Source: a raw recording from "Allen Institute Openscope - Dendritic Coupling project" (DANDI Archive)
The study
The authors image layer 2/3 or layer 5 pyramidal neurons in visual cortex of awake, head-fixed mice, with a dual-beam two-photon mesoscope recording two depths at once. Mice were habituated to Gabor-patch sequences and natural movies, whose patterns were violated in later sessions. The project asks whether coupling between apical dendrites and somata depends on how well visual input matches predictions.

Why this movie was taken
It is one excerpt of many recordings, not chosen for what it shows; it covers a blank screen and regular sequences without violations. Female mouse 621603 (Rbp4-Cre;Camk2a-tTA;Ai93, 160 days old), lateromedial visual area (LM), GCaMP6f in layer 5 pyramidal neurons (brighter when calcium rises). Left: nominal depth 25 µm, aimed at apical dendrites. Right: 355 µm, aimed at cell bodies. A bright cell can ghost at the same spot in the other panel (crosstalk). Blank screen 0 to 9.8 s, then Gabor sequences to 44.4 s: four 0.3 s images and a 0.3 s blank, repeating every 1.5 s. Recorded running speed is 0 cm/s throughout. Motion-corrected and denoised; three raw frames (10.7 Hz) averaged per frame, about 0.28 s apart, which limits fast timing. Contrast is fixed but set separately per panel. Scale not recorded.

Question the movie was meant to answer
Does calcium signal change in either plane, where and when, and does any change relate to the visual stimulus or to the other plane?

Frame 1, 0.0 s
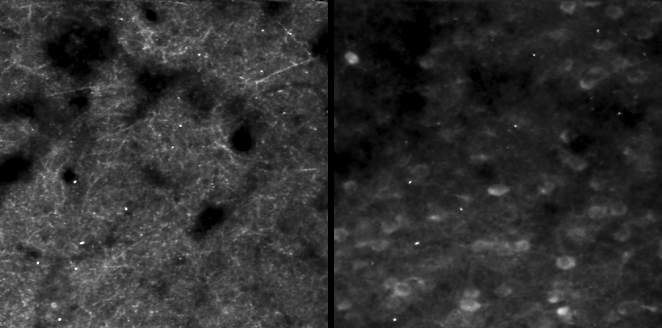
Layer 5 pyramidal neurons span the cortical depth, with cell bodies and basal dendrites deep down and an apical trunk that branches into a tuft near the surface. In other work, the tuft in layer 1 receives much of the feedback from higher areas, while the soma and basal dendrites integrate more local and feedforward input. Back-propagating spikes carry somatic firing up to the tuft, and dendritic calcium spikes can drive bursts at the soma. GCaMP6f reports the resulting calcium, so the two planes can test whether tuft and soma act together, first during a blank screen and then during predictable Gabor sequences.

At this blank-screen start, the superficial plane is a dense felt of fine processes with a few longer dendrite-like segments, broken by dark gaps that are probably blood vessels. The deep plane holds scattered somata, several ring-shaped because GCaMP6f is largely excluded from the nucleus. Most are dim and a few brighter, but one frame cannot separate elevated calcium from stronger expression, so this is only a baseline. Several compact bright puncta sit at matching places in both planes, most likely crosstalk rather than coupled activity. No tuft branch can be traced to its own soma here.

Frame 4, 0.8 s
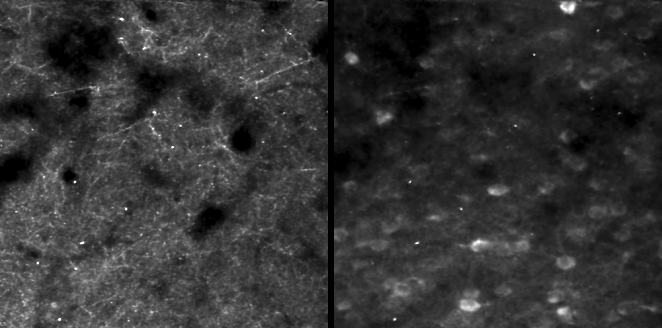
Individual layer 5 neurons are becoming active without a patterned stimulus: the screen is still blank and the mouse is not running, so this is spontaneous activity, perhaps tied to internal state. The diffuse background from unresolved processes climbs in both planes at the same time, so a shared rise underlies the individual events. One soma at the edge of the deep plane brightens sharply by 0.6 s. By 0.8 s others have joined, including a previously almost invisible cell and one in a row of somata, while most neighbours show no transient of their own. A rise within one or two frames fits spike-driven calcium entry, probably short bursts.

Near the surface, separate strings of bright puncta light with the edge soma by 0.6 s, and one long, thin segment begins to brighten by 0.8 s. Restricted branches probably reflect activity in a few tufts, by back-propagating spikes or dendritic calcium spikes, though the beaded strings could be axons. The two planes rise together within the frame resolution, but no branch can be assigned to a soma. The faint line at the matching spot in the deep plane is most likely crosstalk from the superficial segment.

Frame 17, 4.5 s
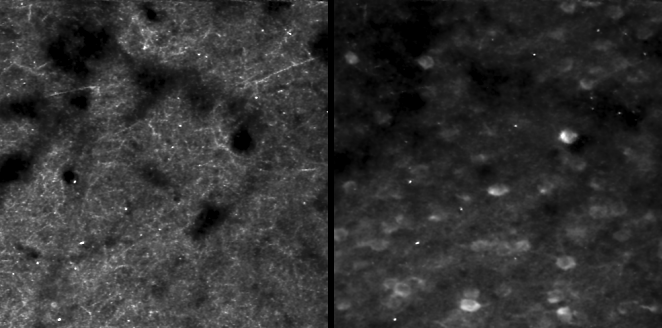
The spontaneous activity passes from cell to cell, with each layer 5 neuron probably firing its own short burst while the screen stays blank. The cells active at 0.8 s fade by about 2 s. The row soma and a mid-field soma peak at 1.1 to 1.4 s, an upper soma is bright at 2.8 to 3.4 s, a cell on the far side of the deep plane at 3.4 to 3.9 s, and the cell beside a dark gap at 4.5 s. Each rises quickly and then dims, as expected when calcium entry stops and GCaMP6f unbinds. The background of both planes stays raised to about 3.5 s and then falls, so the shared rise also ends.

In the tuft plane, at least five separated branches flare together at 1.1 to 1.7 s and largely fade by 2.8 s. They may belong to one or a few tufts invaded by the same event; the row soma and the mid-field soma are the bright somata at that moment. These continuous, thick dendrites are not the earlier beaded strings, which have already dimmed by 1.1 s as the first soma declines. A short branch lights at 2.8 s alongside the upper soma, but the later somatic events have no obvious tuft partner. Their tufts may lie outside this thin plane or have stayed quiet. The deep plane's faint line brightens and fades with the superficial branch, supporting crosstalk.

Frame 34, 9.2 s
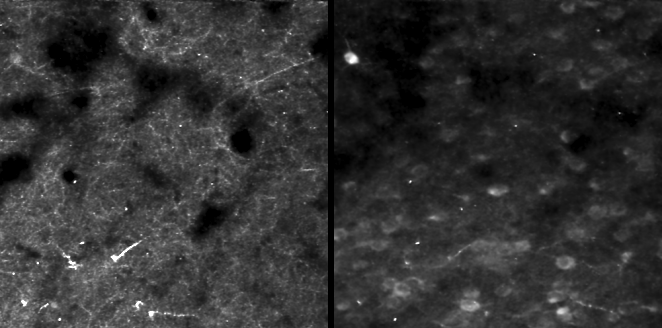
Spontaneous activity continues on the blank screen, and one tuft event now repeats. After a lull to about 6 s, the same separated branches that flared together at 1.1 to 1.7 s light again at 6.7 s and are dim by 7.3 s. Their repeated joint activity fits one tuft, or a few with shared drive, invaded by a back-propagating burst or dendritic calcium spike. The row soma that flared with them the first time also rises, peaking one frame later at 7.0 s, while the mid-field soma stays flat. That makes the row soma the better candidate parent, though no trunk is visible and frame averaging prevents ordering.

A soma in the lower field also brightens, peaking at 7.3 s. Another near the edge, after a small rise, becomes very bright by 8.1 s and declines only slowly to 9.2 s, probably through sustained bursting. Calcium also reveals a thin process leaving it, and its hazy twin in the superficial plane is probably crosstalk.

At 9.2 s a different cluster of tuft branches lights up, before any Gabor appears. Some deep lines match these branches and are likely crosstalk. One long beaded line has no superficial match, so it is probably a local dendrite or axon. A hazy deep patch, probably an out-of-focus soma or trunk, begins to brighten with the cluster.

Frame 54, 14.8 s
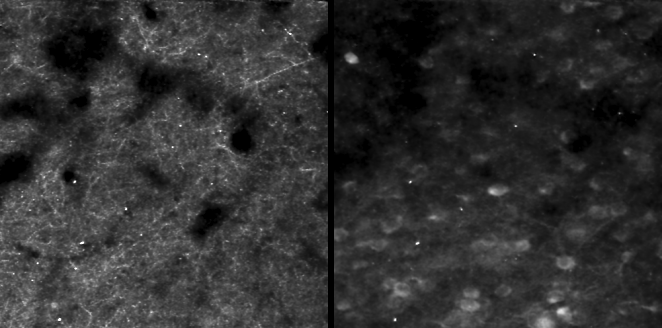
The first Gabor sequences do not recruit the layer 5 population together: cells and tufts stay sparse and staggered, and the background of both planes shows no jump at onset. The tuft cluster lit before onset remains bright at 10.1 s and has nearly faded by 11.2 s, so the Gabors did not start it. The hazy deep patch peaks at 10.1 s, but it had been climbing since 9.2 s together with that cluster, so its rise also began on the blank screen. It is probably an out-of-focus soma or trunk, and could belong to a neuron in the same event.

The edge neuron dims slightly, then surges again by 11.2 s, lighting its attached process. It stays bright through 12.8 s before declining, which fits renewed spiking across several images. Separate tuft branches flare at 12.0 s and largely fade by 12.8 s, but this neuron rose earlier and nothing traces them to it; the small matching deep spots are probably crosstalk.

A small soma with a descending process brightens briefly, peaking at 12.6 s. At 14.0 s a blurred cell at the lower edge flares as thin deep processes appear without superficial matches, probably local dendrites. The tuft plane shows no event with it. In other work on V1, about 40% of somatic transients faded before reaching the tuft [PMC6974354], so a soma firing without a visible tuft signal is not unusual.

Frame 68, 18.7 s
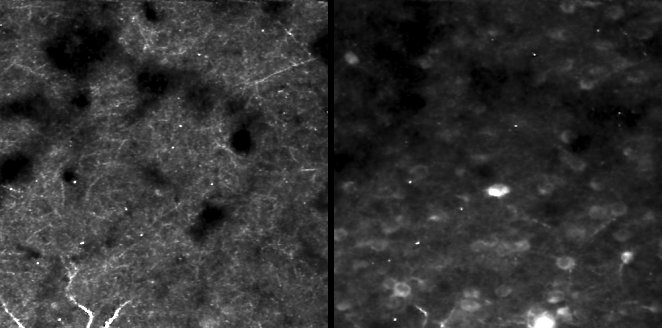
At 18.7 s, cells and tuft branches that had mostly taken turns become strongly active within about half a second. The mid-field soma, only moderately bright until 18.2 s, jumps to near saturation, and the blurred lower-edge cell does the same after a smaller rise at 17.3 s. Thick superficial branches converging toward the lower edge also flare, which fits a strong dendritic calcium spike or a back-propagating burst. This is a candidate for soma-tuft coupling, but their common trunk probably lies outside the field, and short matching deep segments are likely crosstalk. Those branches stayed dark when the lower-edge cell flared at 14.0 s. If they are its tuft, only its stronger firing reaches them. Beaded deep processes without superficial partners light up too, one heading away from the mid-field soma, perhaps its dendrite or axon.

Before this, the edge neuron keeps fading, a small soma with a descending process rises by 16.2 s and stays active, and a ring-shaped soma peaks at 17.9 s. The joint event falls near the end of a Gabor sequence, but preceding sequences evoked no such response, so visual drive remains unproven.

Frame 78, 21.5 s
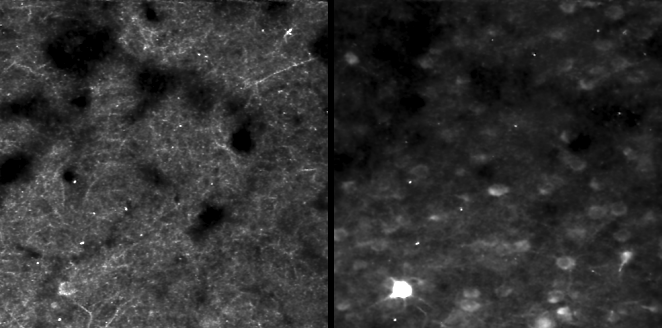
The layer 5 cells active together at 18.7 s now recover separately, and by 21.5 s a different neuron is firing hard. The converging tuft branches lose most of their signal by 19.3 s and are faint by 20.7 s, while the blurred lower-edge cell is still very bright at 19.6 s. Thin dendrites may clear calcium faster, or that cell may have kept spiking, though display saturation hides the true peaks.

A ring-shaped soma, near baseline at 20.9 s, is saturated at 21.5 s and reveals short radiating processes, probably basal dendrites filled with calcium by a strong burst. Its ring-like twin in the superficial plane is most likely crosstalk. A small tuft branch far from it also flares, without a clear deep partner, and the small soma with a descending process rises again after fading.

These events come late in a Gabor sequence, as at 18.7 s, but they involve different cells, and the intervening sequence evoked no comparable burst. That argues against reliable stimulus locking.

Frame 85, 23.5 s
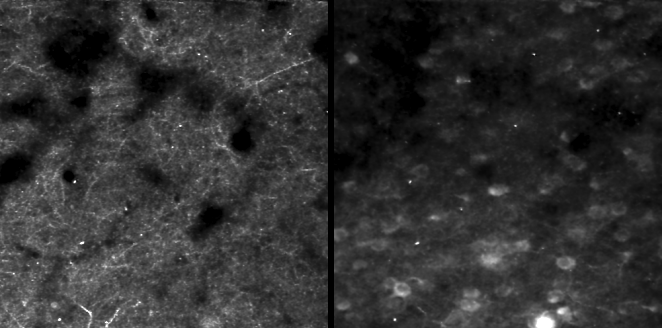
The converging tuft branches and the blurred lower-edge cell fire together again, repeating part of the 18.7 s event and strengthening the case that they belong to one neuron. The branches are already lit at 22.3 s. By 22.9 s they are very bright and the cell is saturated, which fits a back-propagating burst or a dendritic calcium spike; sampling cannot show which compartment led. No mid-field soma flares strongly with them this time, so the earlier coincidence with one was probably chance. The branches again dim first, while the cell is still bright at 23.5 s.

Meanwhile the saturated ring-shaped soma recovers, its nucleus dark again by 22.9 s, so its burst was brief. Its superficial twin vanishes too, as crosstalk should. The distant tuft branch and the small soma with a descending process also fade.

By 23.5 s a hazy patch, probably an out-of-focus soma, is brightening. The joint event begins around a sequence's second image, earlier than at 18.7 s, again arguing against stimulus locking.

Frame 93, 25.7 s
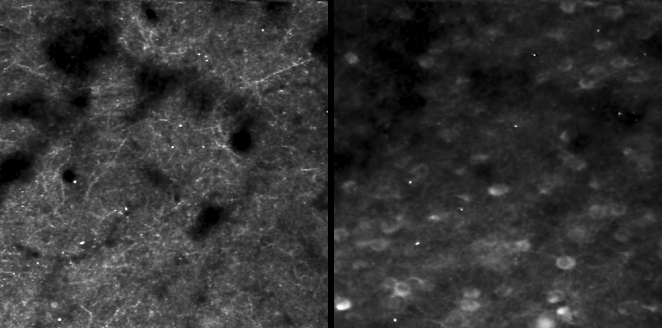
The paired tuft branches and blurred lower-edge cell return toward baseline, and no new tuft event replaces theirs. The branches are weak by 24.3 s, whereas the cell dims steadily without rebounding and is only a moderate haze by 25.7 s. This smooth decline suggests that strong spiking had stopped. Thin dendrites, with more membrane per volume, probably extrude calcium faster than the soma, although saturation hides the cell's early decay. The hazy patch also fades by 24.3 s, so its activity was brief.

Firing then passes to another neuron: a soma in a lower corner of the deep plane stays dim through 25.1 s, brightens at 25.4 s and is near saturation at 25.7 s, probably from a burst. A small cell beside the lower-edge cell rises more modestly at about the same time. Neither has an obvious superficial partner, but their tufts may lie outside the imaged plane.

Beneath these events, the diffuse background of both planes begins to climb from about 24.5 s and more steeply by 25.7 s. It spans nearly the whole field, so it probably sums many unresolved dendrites and axons. It builds across an entire sequence, so it could reflect internal state as easily as the images.

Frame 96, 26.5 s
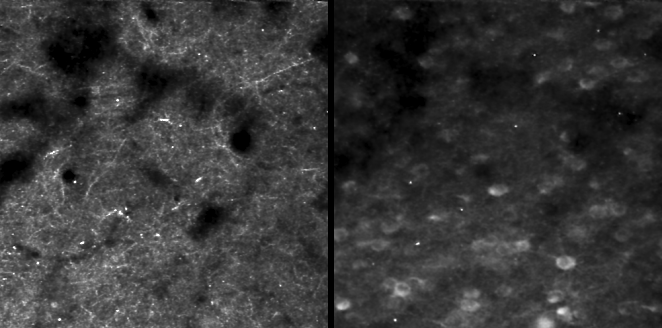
Both planes now brighten together: at 26.0 s the diffuse background, largely unresolved dendrites and axons, steps up across almost the whole field near the surface and around the deep somata. The image does not shift sideways, and a slow change of focus would not be this abrupt, so this is probably shared calcium activity, perhaps from arousal or common input. In other work, such neuropil fluctuations were coherent over at least 200 µm [PMC5519560]. It peaks in the blank between two sequences, but earlier blanks had nothing like it.

On top of it, separated tuft branches gain calcium. One short, beaded branch brightens abruptly at 26.0 s and stays bright. Branches near mid-field, beside a dark gap and farther across the plane build more gradually and are clearest by 26.5 s. They could belong to one tuft invaded by a back-propagating burst or dendritic calcium spike, or to several sharing the same drive.

The lower-corner soma dims from its 25.7 s peak with one small rebound, so it is a poor partner. Several deep somata brighten modestly, including a ring-shaped cell, a small upper cell and a dim, broad soma near the edge that peaks with the branches at 26.5 s. None is strong enough to be named the parent.

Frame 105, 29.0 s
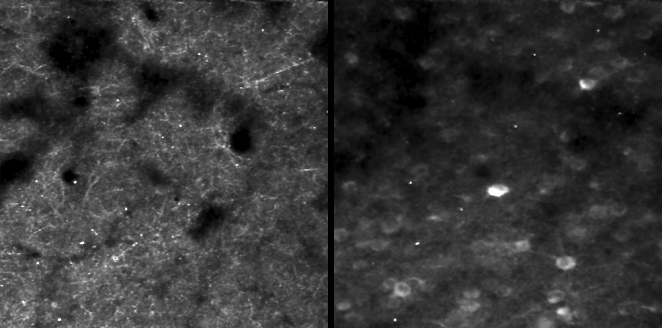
The tuft event ends, and strong calcium signals return to individual layer 5 somata. The separated superficial branches are still bright at 26.8 s but have mostly faded by 27.4 s. A ring-shaped soma reaches a modest peak with them at 26.8 s, but nothing in the deep plane flares strongly, so their parent cells remain unidentified. The field-wide background does not follow them down. It dips after 26.8 s, then stays well above its earlier level in both planes and peaks again at 29.0 s, so the shared active state persists.

One soma in a row of dim neighbours then flares at 27.7 to 27.9 s, is much weaker by 28.2 s and has nearly recovered by 29.0 s. Such a short transient fits a few spikes. Between 28.5 and 29.0 s, a mid-field soma brightens to near saturation and a distant upper soma rises strongly, both probably firing bursts. The mid-field cell is probably the one that flared at 18.7 s, yet the converging tuft branches stay quiet, further weakening any link between them. A faint lower set of superficial puncta appears at 29.0 s along the cluster that lit around 9.5 s, so part of that tuft is active again.

The first flare is near a sequence onset and the later pair near its end, in the blank. Late bursts recur, but in a few cells and not every sequence, so visual drive remains unproven.

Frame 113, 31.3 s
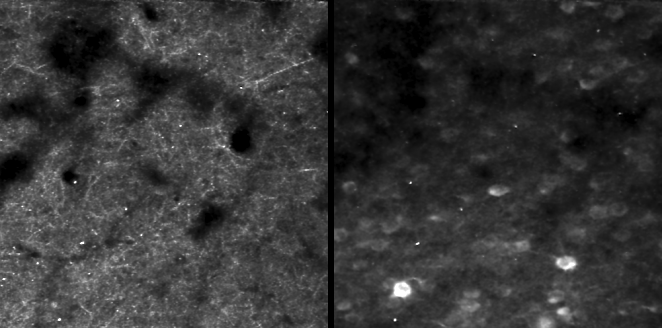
Firing passes from the two strongly active layer 5 neurons to a different pair, while the background of both planes stays high and resolved tuft branches are mostly quiet. The mid-field soma and the distant upper soma remain bright at 29.3 s, then dim by 29.9 s. The upper cell nears baseline by 30.4 s and the mid-field cell settles at a moderate level, so their bursts have probably ended and calcium is being cleared.

A previously inconspicuous round soma appears at 29.9 s and is barely visible by 30.2 s, consistent with only a few spikes. A lower ring-shaped soma, with a curved process beside it, is brighter by 31.0 s and saturated by 31.3 s, when another ring-shaped cell also flares. Both probably fire bursts, with calcium now obscuring the first cell's dark nucleus. The blurred lower-edge cell also jumps briefly at 31.0 s, again without its converging branches, so those branches do not follow its smaller events.

The faint superficial puncta fade by 29.3 s. Two short branches from the 26.5 s group relight weakly at 30.4 to 30.7 s, but no tuft event clearly accompanies the new pair, though their tufts may lie outside that plane. This pair rises early in a sequence, which weakens any tendency for late bursts.

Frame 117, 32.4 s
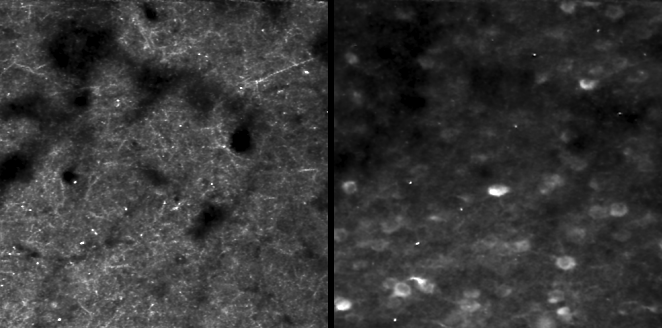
Many layer 5 neurons now fire nearly together, the broadest somatic recruitment so far, with several joining within about half a second. The two ring-shaped somata dim by 31.8 s and their dark nuclei become clearer, so their bursts were brief. The mid-field soma, still moderately bright, surges to near saturation at 31.8 s and stays there, probably a renewed burst. By 32.1 s a lower-corner soma, the one active at 25.7 s, and a cell beside the fading lower ring-shaped soma have brightened. An upper soma and several ring-shaped cells follow by 32.4 s, mostly modestly. The deep background peaks at 32.4 s with them, on top of its raised level, so the recruitment probably extends to cells not resolved here.

The curved process brightens with the neighbouring cell while the ring-shaped soma dims, so it probably belongs to that neighbour.

Only a few superficial puncta brighten, without a clear tuft event. The rises span the last image, the blank and the next onset. The mid-field cell's strong flares have clustered late in sequences, and this time others join it, but most sequences lack such an event, so the hint remains weak.

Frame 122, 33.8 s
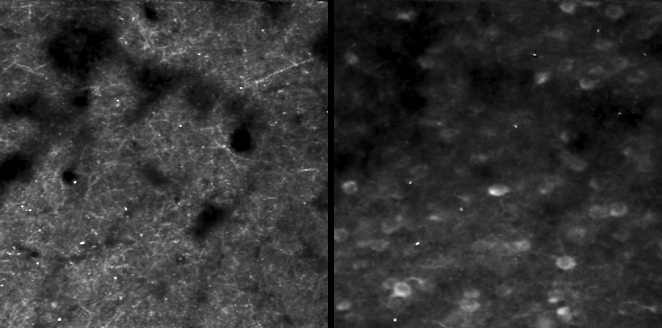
Most of the layer 5 neurons recruited around the last transition fall quiet during this sequence, while the mid-field soma probably keeps firing. The lower-corner soma and the cell with the curved process lose much of their signal by 32.7 s, and the upper soma fades more gradually to 33.0 s, so their bursts were brief. The mid-field soma instead dips at 33.0 s, recovers partly by 33.2 to 33.5 s and dims again by 33.8 s. Its neighbours clear calcium within about half a second, so slow decay alone is unlikely to explain this. Its activity spans nearly the whole sequence, which weakens the hint that it prefers late images.

Two ring-shaped cells peak at 32.7 s and drop by 33.0 s, and a small upper cell peaks at 33.5 s, fitting a few spikes. The edge soma that fired first on the blank screen flares again at 33.2 s, but the beaded superficial strings that lit with it then stay dark, so that pairing does not repeat.

The background of both planes starts to fall. Apart from one short superficial segment at 33.5 s, the tuft plane is quiet, so the sustained somatic activity has no visible tuft partner, although its tuft may lie outside the plane.

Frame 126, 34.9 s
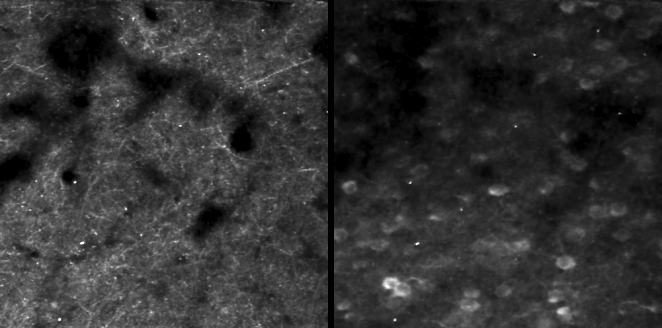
The layer 5 population keeps firing in brief, cell-specific events while the raised background of both planes drains away, losing most of its excess by 34.9 s. The shared active state that began near 26 s is therefore ending. As the mid-field soma declines from 33.8 to 34.4 s, probably because its prolonged firing has ended, two widely separated ring-shaped somata brighten together at 34.1 s. Both lose most of this by 34.4 s, with dark nuclei still visible, which fits only a few spikes each. The small upper cell also finishes fading.

A third event follows: the ring-shaped cell touching the persistently bright lower soma rises slightly at 34.6 s and is near saturation by 34.9 s, probably from a burst. Its neighbour changes little, and neither does the curved process, so this flare gives no reason to assign that process to it.

The paired rise comes about 0.3 s after a sequence onset, and the same two cells also peaked together at 32.7 s, about 0.4 s after the previous onset. Two repeats make shared input, possibly from an early image, a real possibility. Earlier onsets did not visibly recruit the pair, though, so the evidence stays thin. No tuft partner is visible for any of these cells.

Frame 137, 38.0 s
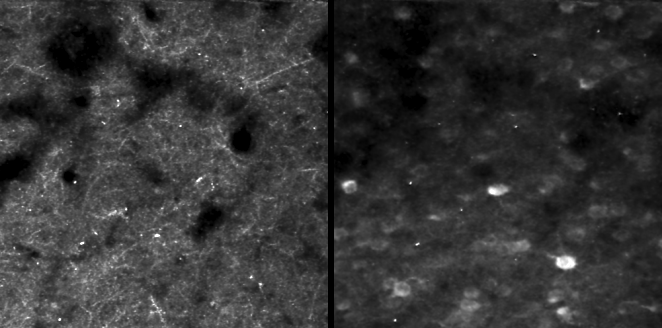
The layer 5 population falls quiet for about two seconds, then several neurons become active late in one sequence, together with separated tuft branches. The ring-shaped cell that burst at 34.9 s has lost most of its calcium by 35.5 s, and the background of both planes reaches its lowest level since 25 s at about 35.2 s. A soma in the row and a short superficial segment rise modestly at 36.6 s, with a small background rise, near the end of a sequence. The onsets at 35.3 and 36.8 s recruit nothing obvious.

By 37.4 s a soma at the edge of the deep plane is saturated and a distant ring-shaped soma is rising. At 38.0 s the edge cell is dimming, while the ring-shaped one saturates and reveals a short process, probably a basal dendrite filled by sustained bursting. The mid-field soma also surges, again around the last image or blank. That revives the hint of late timing, though most sequences still evoke nothing from this cell.

The scattered tuft branches light only after 37.4 s, fitting back-propagating bursts or dendritic calcium spikes. Several are the same branches that rose at 26.5 s, so part of that group acts together again. The mid-field surge, the ring-shaped cell and the dim, broad soma near the edge all rise with them, so timing alone cannot name a parent, and no trunk links them.

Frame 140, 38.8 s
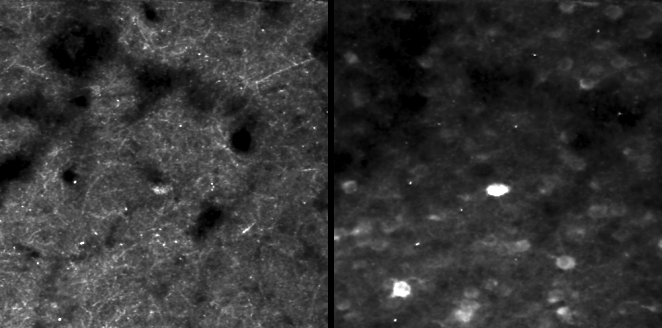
The mid-field soma keeps firing while most tuft branches lit at 38.0 s go quiet, so their shared timing probably did not reflect sustained coupling. Most of those branches have lost much of their signal by 38.3 s, whereas the soma saturates at 38.3 s and stays there, probably through continued spiking. Fast dendritic clearance could explain a lag after a burst, but less easily a loss of tuft signal during ongoing firing. The dim, broad soma near the edge instead peaks at 38.3 s and fades by 38.8 s, as brief as the branches. It also rose with several of them at 26.5 s, so it is a better candidate partner. The hazy patch growing at the mid-field soma's matching superficial position is most likely crosstalk.

The edge and ring-shaped somata dim, the latter's dark nucleus clear again. The lower ring-shaped soma rises slightly at 38.5 s and saturates by 38.8 s, but the curved process beside it does not brighten, supporting a different parent. Blurred deep cells also brighten at 38.8 s. A separate short tuft branch lights from 38.5 s, before the lower soma's main rise, with no traceable parent.

The mid-field activity again spans a sequence onset, so it is not confined to late images.

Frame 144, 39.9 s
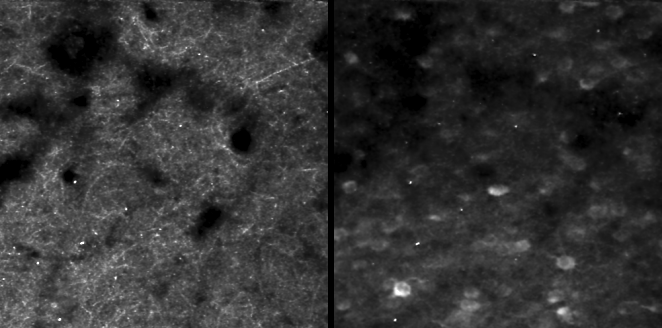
The layer 5 neurons active across the last sequence onset wind down during the sequence, with no strong new burst replacing theirs. The mid-field soma stays near saturation through 39.1 s, then loses much of its calcium by 39.4 s and keeps dimming, so its prolonged spiking has probably stopped. The superficial patch at its matching position vanishes on nearly the same schedule, supporting crosstalk. The lower ring-shaped soma dims more gradually and its dark nucleus becomes clearer, while the curved process changes little. The blurred deep cells fade too, and a small soma near the deep plane's edge brightens modestly at 39.4 to 39.7 s, consistent with a few spikes.

The short tuft branch stays bright through 39.4 s, then fades abruptly by 39.7 s. It matches neither soma's decline, so it could reflect a local dendritic event or an unseen parent. The new sequence has just begun at 39.9 s, too early to judge a response.

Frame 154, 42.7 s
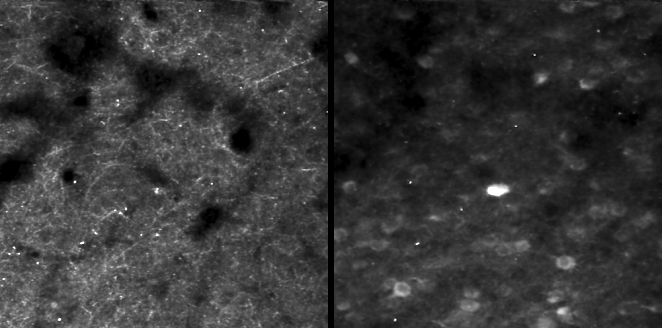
The layer 5 population stays quiet through most of one sequence, then produces two brief events in which somata and tuft branches light together, each with a rise in the background of both planes. As the lower ring-shaped soma finishes fading, a cup-shaped upper soma flares at 41.1 to 41.3 s and has lost most of this by 41.9 s, fitting a few spikes. Separated short tuft branches light at 41.1 to 41.3 s and vanish on the same schedule, but the mid-field soma barely rises. Several are the branches seen at 26.5 and 38.0 s. The dim, broad soma near the edge rises with them for a third time, whereas the cup-shaped cell burst at 29.0 s without them, so the dim soma is the better candidate partner.

By 42.7 s the mid-field soma jumps from near baseline to saturation, probably in a burst, and a small upper soma brightens more modestly. A few of the branches light again, more weakly, now without a rise in the dim soma. So the group does not follow one soma perfectly, and several tufts may overlap. The spot matching the mid-field soma is most likely crosstalk.

Both events fall in the last image or blank. With the rises at 36.6 and 38.0 s, four of the last five sequences show a late background rise, so this activity may be weakly timed by the sequence.

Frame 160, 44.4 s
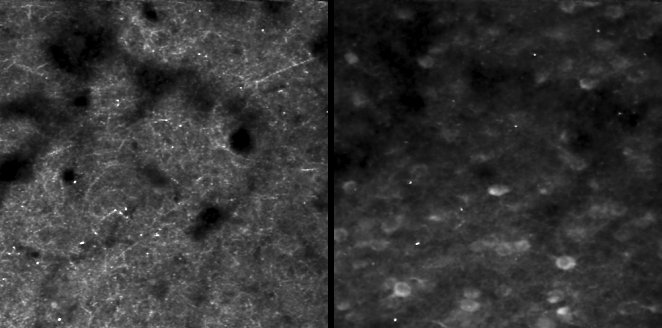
The layer 5 cells active at the last blank recover through a Gabor sequence, and a weak tuft event closes the excerpt. The mid-field soma is still near saturation at 43.0 s, then dims without rebounding to near its resting brightness by 44.4 s. Its burst has probably ended and calcium is being cleared. Its superficial twin disappears by 43.3 s, as expected of crosstalk. The small upper soma fades too, another upper soma peaks weakly at 43.0 s, and the ring-shaped cell that burst at 38.0 s brightens modestly at 43.3 s. The lower ring-shaped and lower-edge cells stay near or below their earlier level.

At 43.9 to 44.4 s, in the last image and blank, some short tuft branches of the 26.5 s group brighten again, the background of both planes rises, and the dim, broad soma near the edge rises with them.

Across the excerpt, calcium changes in both planes, in shifting subsets of cells and branches over a background the planes share, even before any Gabor. No cell responds to every sequence, although the background tends to rise around the last image and blank. The strongest soma-tuft candidates are groups that repeated: the lower-edge cell with the converging branches, the row soma with the branches at 1.4 and 6.7 s, and the dim edge soma with the late group. None has a traceable trunk.

